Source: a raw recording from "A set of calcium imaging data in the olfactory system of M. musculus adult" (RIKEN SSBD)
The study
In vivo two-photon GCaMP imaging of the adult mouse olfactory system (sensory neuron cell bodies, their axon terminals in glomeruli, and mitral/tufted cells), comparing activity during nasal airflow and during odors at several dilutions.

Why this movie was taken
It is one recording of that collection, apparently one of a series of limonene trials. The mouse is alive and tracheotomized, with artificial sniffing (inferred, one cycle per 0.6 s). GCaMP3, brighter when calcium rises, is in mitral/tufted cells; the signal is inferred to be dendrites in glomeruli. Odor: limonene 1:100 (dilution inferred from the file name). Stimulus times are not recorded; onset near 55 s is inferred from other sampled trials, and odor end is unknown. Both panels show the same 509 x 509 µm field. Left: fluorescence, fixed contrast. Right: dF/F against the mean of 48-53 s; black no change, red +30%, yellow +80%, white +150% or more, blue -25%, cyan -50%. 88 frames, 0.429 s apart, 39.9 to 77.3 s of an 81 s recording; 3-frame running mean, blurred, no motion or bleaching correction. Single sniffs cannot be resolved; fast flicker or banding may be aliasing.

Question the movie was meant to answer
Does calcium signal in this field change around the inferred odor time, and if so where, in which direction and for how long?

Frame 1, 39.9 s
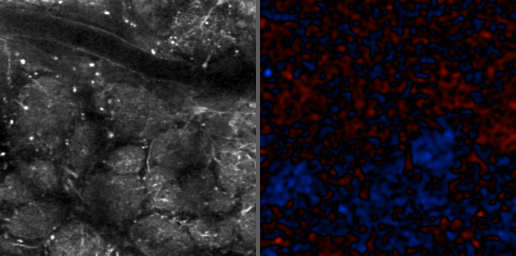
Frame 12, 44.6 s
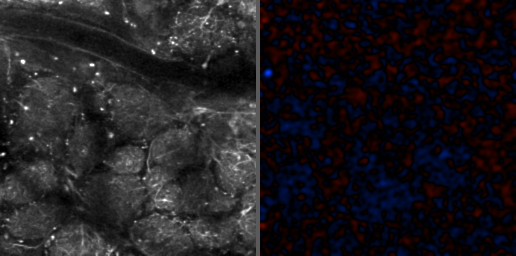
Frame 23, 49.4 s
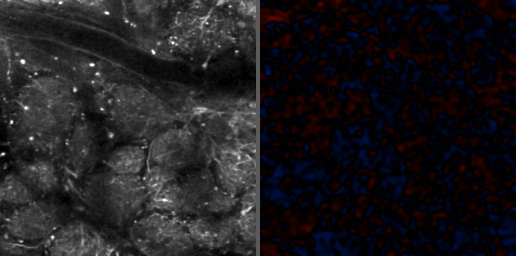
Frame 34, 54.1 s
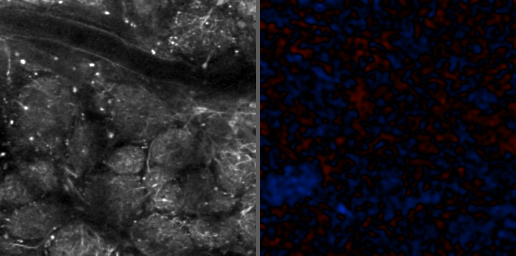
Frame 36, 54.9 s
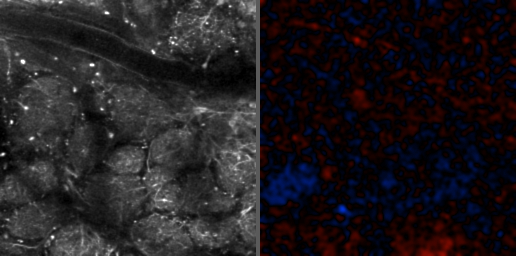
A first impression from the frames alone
The odor-suppressed glomerulus keeps a weakened airflow-like beat in step with excited neighbors. Its tufts waver with a period of about 1.5 s before odor (crests 40.8, 42.5 s). During the response they sit about 15% low, with a weaker beat by the notes' measurement, and afterward they crest again (70.9, 73.9, 75.2 s). Near 64.8 s the suppressed tufts shallow while excited ones crest. Inhibition following each excitatory pulse should deepen the suppression at that moment, so a reduced gain of a shared rhythmic drive fits better. This is inference: GCaMP3 lag and aliasing can hide the true phase. The notes report that two other trials repeat it. An odor erasing an airflow response, rather than subtracting a steady amount, would change how suppression is read.

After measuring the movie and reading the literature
Odor-suppressed glomerulus keeps a weaker sniff rhythm
In three of three trials of one field, limonene dims one glomerulus of a mouse's olfactory bulb by about a fifth and shrinks its sniff-paced flicker to 30-50%, while the flicker stays in time with one excited neighbor; why it shrinks was not tested.

No movie here stops the airflow, images sensory terminals or blocks inhibition. What follows is a description of one glomerulus, in one field, over three trials; its cause is untested.

In 3 of 3 trials a glomerulus beside limonene-excited neighbors loses 21-23% of its light, then overshoots by 6-8%. Its small beat falls to 0.48, 0.30 and 0.49 of the pre-odor size and recovers. No equally long pre-odor window is as weak. Two unsuppressed, unexcited glomeruli keep 83-105% of theirs, and six excited ones gain, so the drop is not a field-wide loss of sniff signal.

The processing could have produced the apparent rhythm, and in part did. The 1.5 s period is an alias of a 0.6 s sniff (inferred) sampled every 0.429 s. The 3-frame average leaves about 19% of the beat, equally in all epochs, so the ratios stand but absolute size is reconstructed. Gamma and region size hardly alter the ratio. The phase slope down the rows has the sign of an alias but a smaller size than predicted, so only near-row phases are trusted. There the suppressed beat lies +3 to +12 degrees from the small round excited neighbor, -21 to +13 with other choices. 'In step with neighbors' is thus firm for one; the right glomerulus is 12-37 degrees off under either correction. In one trial the broadband traces hardly correlate.

Stray light from neighbors remains a partial concern. Dark gaps carry an odor-time beat, and my first test, a straight-line fit, could not tell simulated bleed from the data. Two comparisons do favor the glomerulus's own tufts: their pattern matches the residue better than simulated bleed (r 0.54-0.78 against at most 0.40), and a two-source fit assigns bleed no positive share. The true residue may still be smaller than measured.

The absence of inversion counts against strong, fast inhibition after each neighboring pulse. It does not show reduced gain. Steady inhibition through a spike threshold, or through GCaMP3's supralinear response, would also shrink mean and beat together, as seen. Beat, suppression and resting brightness share one map, so space cannot separate these. 'Erasing' is too strong.

The nearest paper opened, PMC8059884, reports that suppressed mitral/tufted calcium nearly always accompanies suppressed glutamate input. Left as new is a residual beat's size and phase in one suppressed glomerulus. The likely source paper and two close studies were not read, so even that may be in print.

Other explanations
1. Steady subtraction through a spike threshold or supralinear GCaMP3. Predicts the same joint fall of mean and beat; nothing here counts against it. About 0.4 as the mechanism within the best explanation. It defeats 'rather than subtracting a steady amount'.
2. Inhibition after each excitatory pulse. Neighbors' beats grow, but the suppressed beat does not invert: within about -21 to +38 deg of round. Only a strong, fast form is disfavored; slow inhibition would look steady. About 0.07 as source of the visible beat.
3. Bleed-through from bright neighbors. For: gaps carry a 0.1-0.8 count in-phase beat, slope-intercept cannot exclude it, and in Limonene_6 the residue rises slightly to the rim (0.59 to 0.74). Against: correlation with own tufts and two-source fit; flat in main and Limonene_4. As the whole residue about 0.12; partial contribution likely, making the true residue smaller. Bleed cannot explain the fall itself.
4. A true 1.5 s rhythm: contradicted by alias frequency and sign of row-phase slope. About 0.03.
5. Motion, focus, lamp, bleaching: zero field shift between trials (within-trial motion not tracked), other glomeruli keep their beat, recovery. About 0.03.
6. Cells of one glomerulus shifting apart in phase, partly cancelling. Mean phase barely moves and the second harmonic is near noise, but cell-level spread is untested. About 0.15.

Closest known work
Nearest opened: PMC8059884 (opened; Moran et al. 2021). Same: odor-suppressed mitral/tufted glomerular tufts under artificial inhalation; suppressed calcium nearly always accompanied by suppressed glutamate (abstract). Differs: the passages read give no amplitude or phase of a residual sniff beat. Left as new: only that measurement, in one glomerulus.
PMC6597857 (opened): inhalation-linked suppression in 9% of mitral and 2% of tufted cell-odor pairs; detectability depends on baseline. Differs: single cells, 0.25 Hz inhalation, dips rather than beat size.
PMC7378796 (opened): sniff-locking without odor; inhibitory odor responses plotted against inhalation as spike rate. This could contain the equivalent in spikes; modulation depth was not found in the passages read.
PMC7335155 (opened): notes inhibitory sensory-neuron responses, so a peripheral cause is plausible.
PMC13116878 (opened): basal glomerular activity depends partly on airflow.
PMC3610170 (opened): sniff-locked glomerular signals; no residual-beat measure in passages read.
PMC6474342 and PMC5830510, probably closer on suppression under artificial sniffing, are not in the open collection.

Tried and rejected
Slope-intercept test for bleed: failed its positive control and is no longer used. High-pass correlation of suppressed and round traces: 0.42-0.69 in main, 0.06, -0.03, 0.86 in Limonene_4, 0.49-0.79 in Limonene_6; broadband noise passes this filter, but the low Limonene_4 values count against a visually obvious lockstep there. Row-phase slope: -102 to -184 deg per frame height, not the predicted -257, and poorly focused in Limonene_6 after odor (R 0.79). Phases of distant glomeruli therefore depend on the correction: bottom-centre +19 to +30 deg with the full one, -14 to -3 with a slope taken from the same data (partly circular); the right glomerulus is -12 to -37 deg off under either. Second harmonic near noise. Sliding amplitudes are distorted at onset and offset.

